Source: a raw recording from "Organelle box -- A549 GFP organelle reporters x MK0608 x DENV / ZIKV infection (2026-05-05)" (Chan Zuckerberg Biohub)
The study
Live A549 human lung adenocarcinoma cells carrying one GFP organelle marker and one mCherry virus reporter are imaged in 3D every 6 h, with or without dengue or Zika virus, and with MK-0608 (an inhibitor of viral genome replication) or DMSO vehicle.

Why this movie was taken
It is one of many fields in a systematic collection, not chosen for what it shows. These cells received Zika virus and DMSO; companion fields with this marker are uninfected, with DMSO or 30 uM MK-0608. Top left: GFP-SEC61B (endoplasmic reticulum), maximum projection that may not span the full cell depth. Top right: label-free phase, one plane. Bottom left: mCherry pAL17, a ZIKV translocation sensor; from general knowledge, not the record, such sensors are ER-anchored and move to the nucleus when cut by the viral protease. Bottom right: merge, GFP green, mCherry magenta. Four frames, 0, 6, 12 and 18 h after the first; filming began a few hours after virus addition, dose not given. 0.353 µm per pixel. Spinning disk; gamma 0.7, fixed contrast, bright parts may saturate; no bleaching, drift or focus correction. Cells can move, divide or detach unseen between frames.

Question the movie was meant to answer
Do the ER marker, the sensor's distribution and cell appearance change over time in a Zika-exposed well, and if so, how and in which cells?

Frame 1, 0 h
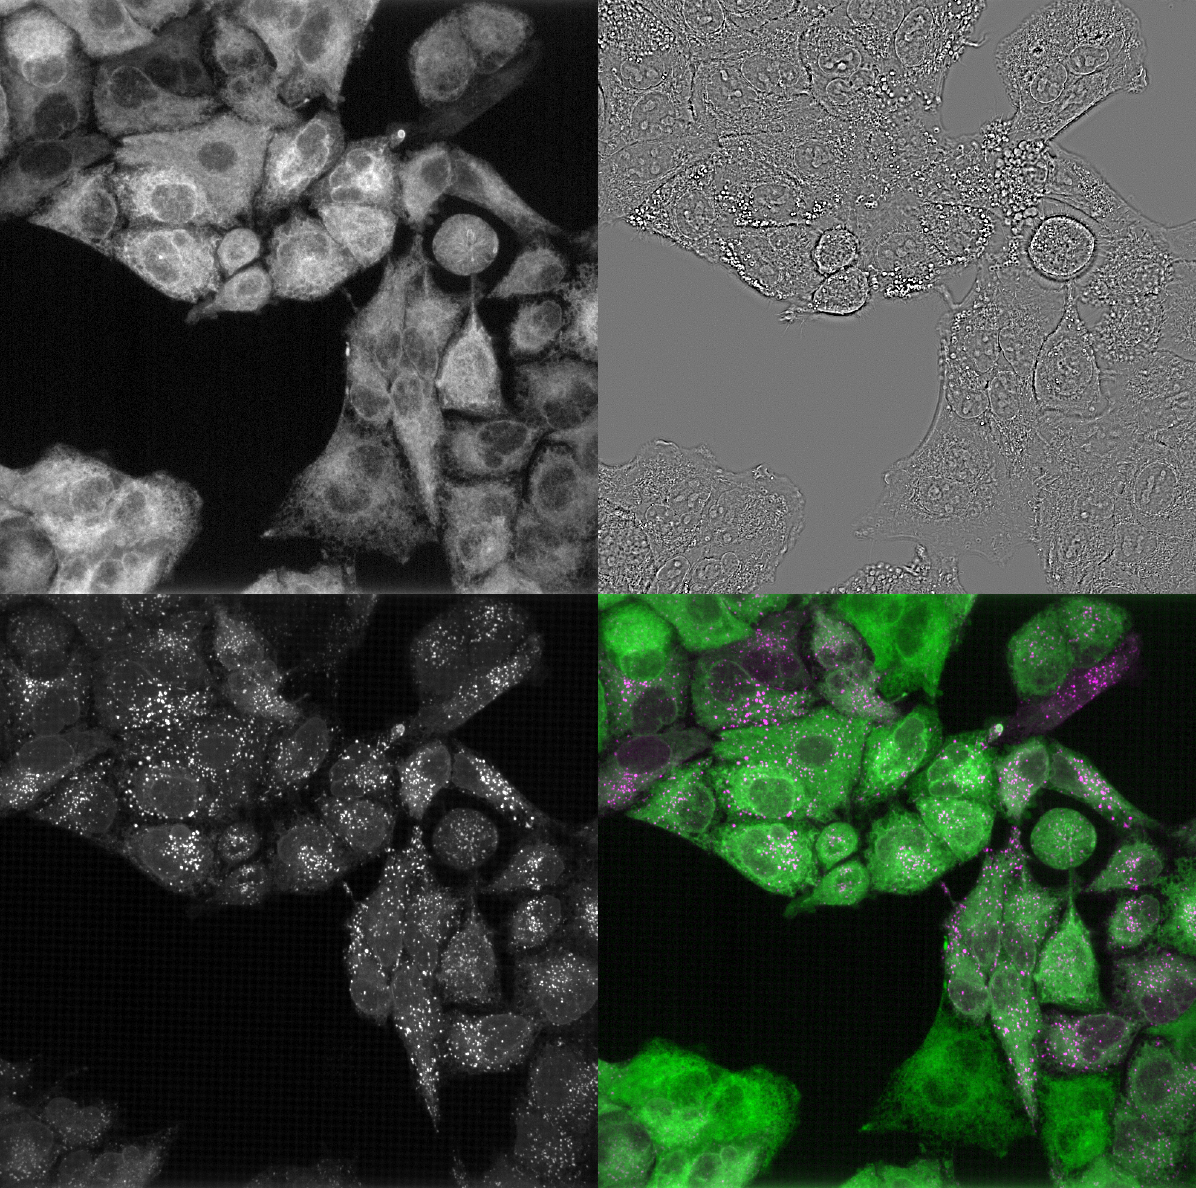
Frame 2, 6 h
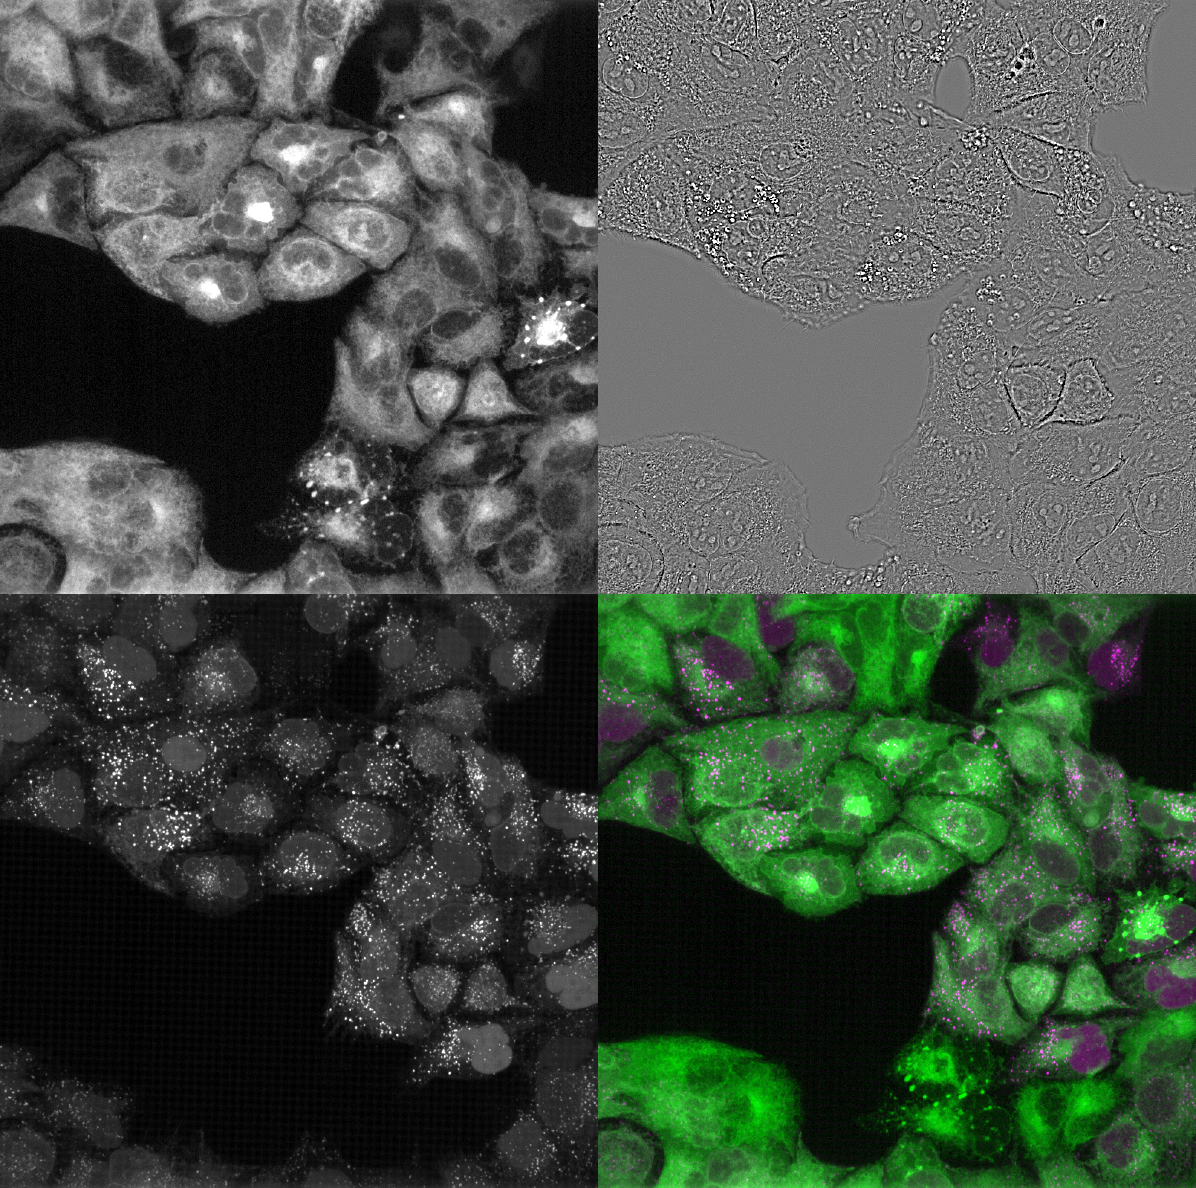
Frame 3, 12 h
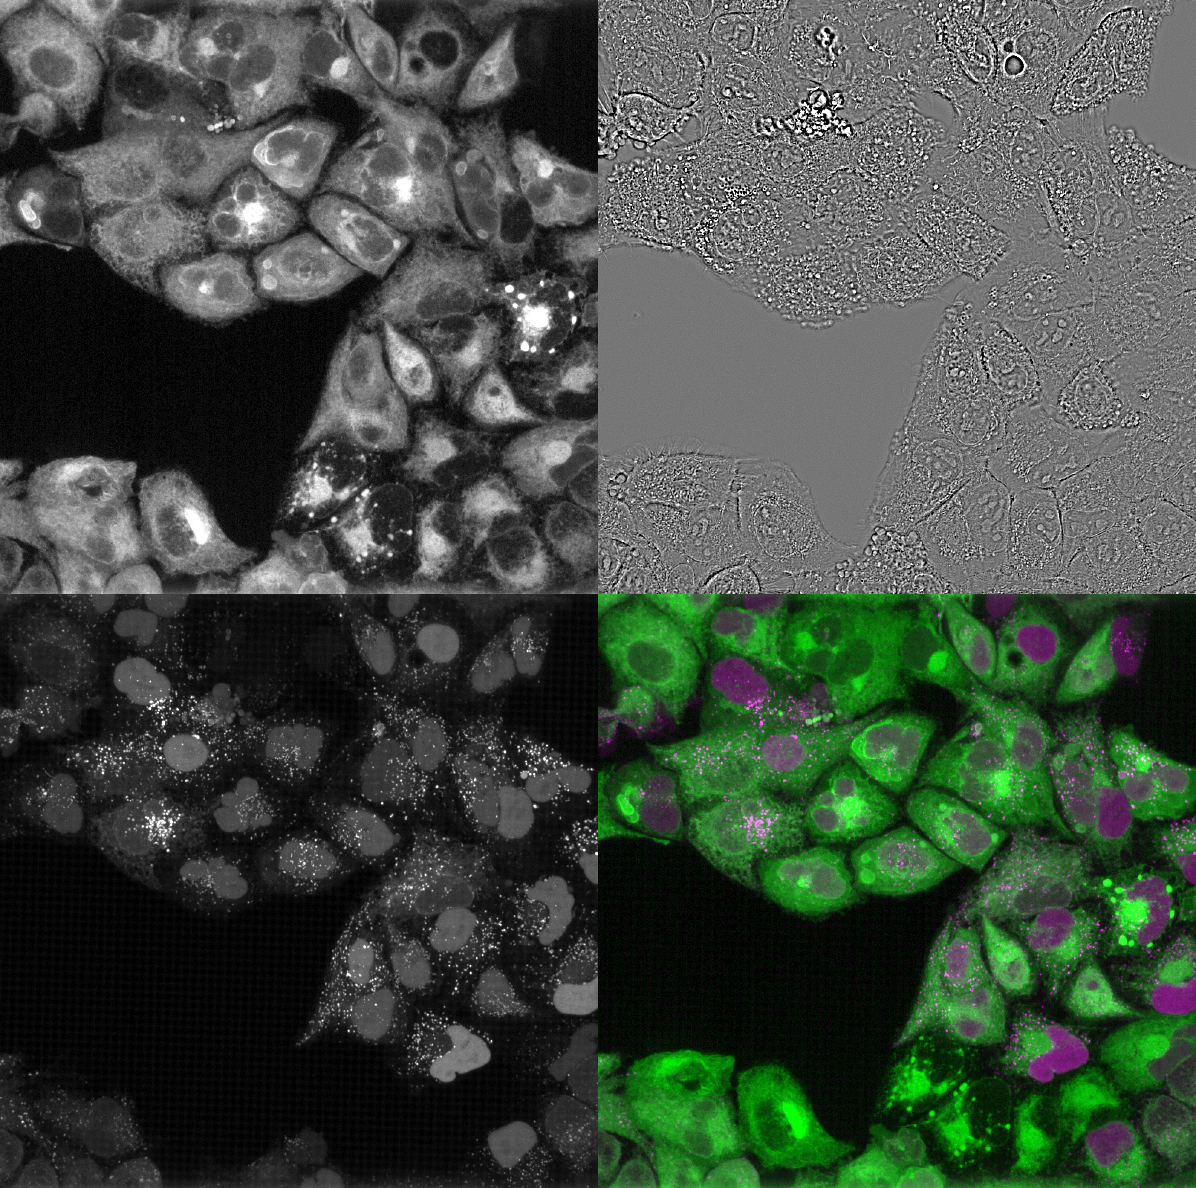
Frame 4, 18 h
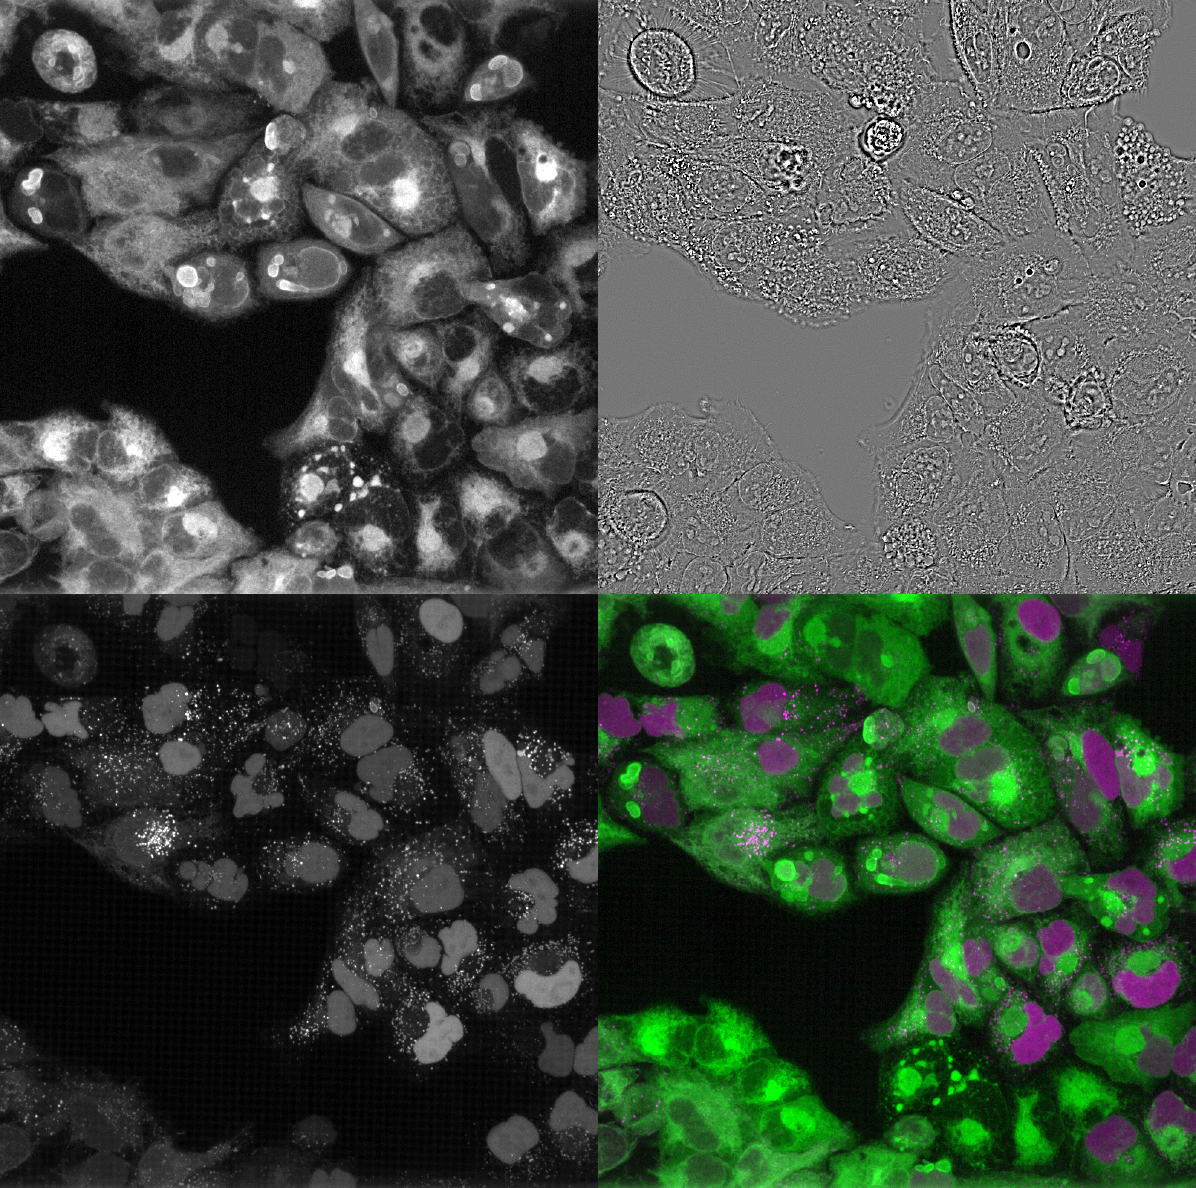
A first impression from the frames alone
Small SEC61B bodies become larger, bright-rimmed spheres and rods. Seen: at 12 h these cells contain small bright bodies beside the nucleus; at 18 h they hold larger, sharply bounded bodies, some brighter at the rim than inside and at least one elongated. Known: ER whorls marked by GFP-SEC61B occur in ER-stressed cells (PMC8026990). Inference: membrane may be coiling into whorls or closing around a core that excludes SEC61B. A rim in a projection could also be a hollow ER-bounded vacuole or a wrapped lipid droplet.

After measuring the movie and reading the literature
Zika-exposed cells hold bright-rimmed ER bodies
In one Zika-exposed well, nine hand-picked cells gather an endoplasmic-reticulum marker into sharp balls and rods, 20 of 26 of them measurably brighter at the rim, that look like known stress-induced membrane whorls but whose internal structure and cause are untested.

No test available here can show membrane layers, z position, DNA content or ER stress, and there is no infected, drug-treated field. What the bodies are made of and why they form is therefore inferred.

What is seen: two compact cells hold sharply bounded SEC61B bodies at 18 h, 8 of 8 of those measured with a rim brighter than the core. Across three Zika fields I picked 26 rim-like bodies in 9 cells by eye; 20 of 26 pass a rim test and 6 fail. The count describes those cells only. None was seen in three uninfected fields. All infected fields come from one well, so a link with infection is likely but not replicated, and cause is untested.

The reported time course is only partly right. The right cell already had rimmed bodies at 12 h; they became brighter and more numerous, not clearly larger. The left cell had a solid mass at 12 h. No body can be followed across 6 h.

Could the display or projection have made this? Gamma was undone, and clipping flattens rims. A uniformly filled ball shows no rim in a simulated maximum projection. Projection can, however, stack separate objects, and the wall estimate depends on an assumed blur. Most ratios fit a thick wall or partly filled body; two (1.89 and 2.30) approach a thin shell, which favours a vacuole or nuclear lobe in those cases.

The nearest opened paper, PMC8026990, shows GFP-Sec61beta-positive oval whorls of similar size and number under drug-induced ER stress. Zika itself was reported to give a dense perinuclear ER crescent (PMC7708840) and ER vacuoles (PMC6971992). Whorl-like condensation is my best reading, about even odds; vacuoles and nuclear lobes explain some bodies.

One feature departs from a simple whorl. In 5 of 26 bodies, in 3 of 9 cells, the centre carries the nuclear sensor at 0.8 or more of the nuclear level. In the left cell's largest sphere it is centred to 1 px, and a sensor-filled lobe lay in that region at 12 h without bright SEC61B. Against a general rule: 21 of 26 lack it, a second lobe of the same cell stayed uncoated, and stacking in z is possible. I found no report of this in the papers read, from limited searches. Z sections with a DNA stain would settle it; EM would settle the whorls.

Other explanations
1. Swollen ER or nuclear-envelope vacuole. About 20%. For: ER-derived vacuoles reported in Zika infection (review PMC6971992; primary paper Monel 2017 not openable); phase rings around some bodies; rod and right-hand body of R lie on the nuclear rim; ratios 2.30 and 1.89 in two bodies. Against: in most bodies the interior is well above its surroundings and the rim contrast is below a thin shell.

2. SEC61B membrane around, or stacked in z over, nuclear lobes or micronuclei. About 60% for the largest L sphere; at most 5 of 26 bodies, 3 of 9 cells. For: in 5 of 26 the central sensor is >=0.8 of the nuclear level (L sphere 0.85; NE cell 0.90, 1.08; cell at (150-160,460) 0.81, 1.13). For the L sphere the best-fitting offset between sensor lobe and disc is 1 px (correlation 0.72 versus 0.71 unshifted). At 12 h a sensor-filled lobe in that region had GFP like the nucleus (0.29 versus 0.27); at 18 h the sphere was 0.75 with sensor 0.148. Against: 21 of 26 have no such core, including 4 of 4 in R and 3 of 3 in W; a second L lobe stayed uncoated (GFP 0.27); projection may stack objects; the dimmer cell's values may include puncta. The NE body at (75,512) could be an ordinary nuclear lobe with its envelope.

3. Membrane around lipid droplets or inclusions. About 5%. Against: filled interior; no consistent phase droplet. No droplet marker.

4. GFP-driven OSER or dying-cell change independent of virus. About 15%. For: some bodies are in rounded cells; one infected well only. Against: absent in three uninfected fields with the same tag, including their rounded cells.

5. Display or projection artefact. About 5% for the rims as such.

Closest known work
Nearest, opened: PMC8026990. Thapsigargin and other ER stressors make oval ER rings up to 5 um, about 3 per cell, GFP-Sec61beta-positive and multilayered by EM. Same: marker, shape, number, size. Differs: drug stress in NRK cells, no Zika; it cites whorls in herpes simplex infection. Left as new: only the sight of whorl-like bodies in Zika-exposed A549 cells, and a sensor-filled core in 5 of 26.
PMC7708840 (opened): Zika in U87 cells with Sec61beta-GFP gives a dense perinuclear crescent of tubular ER. Same virus and marker; resembles the juxtanuclear masses here. No rimmed spheres or rods in the passages read.
PMC6971992 (opened): review; ER-derived vacuoles and paraptosis-like death in Zika infection.
PMC9640912 (opened): cleavable ER-to-nucleus reporter; perinuclear ER brightens in dengue infection. No such bodies in the passages read.
PMC7381349 (opened) and PMC8080619 (opened): the passages read hold nothing on such bodies or on SEC61B-coated nuclear lobes.

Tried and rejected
Rejected: saturation or gamma as cause of the rims (linearised profiles; clip counts); a uniformly filled ball in projection (simulation); GFP bleed-through as source of the sensor core (21 of 26 bodies lack it, including bright ones).
Not usable: sensor intensity as a per-cell infection call; the automatic detector as a count, since it misses R bodies and picks up debris.
Not possible: following bodies over 6 h, z position, direct reading of Monel 2017.
Withdrawn from my first draft: a general "partly supported" for the whorl reading, and the claim that rim/core was 1.1-1.5 throughout; over 26 candidates it runs 1.04 to 2.30.

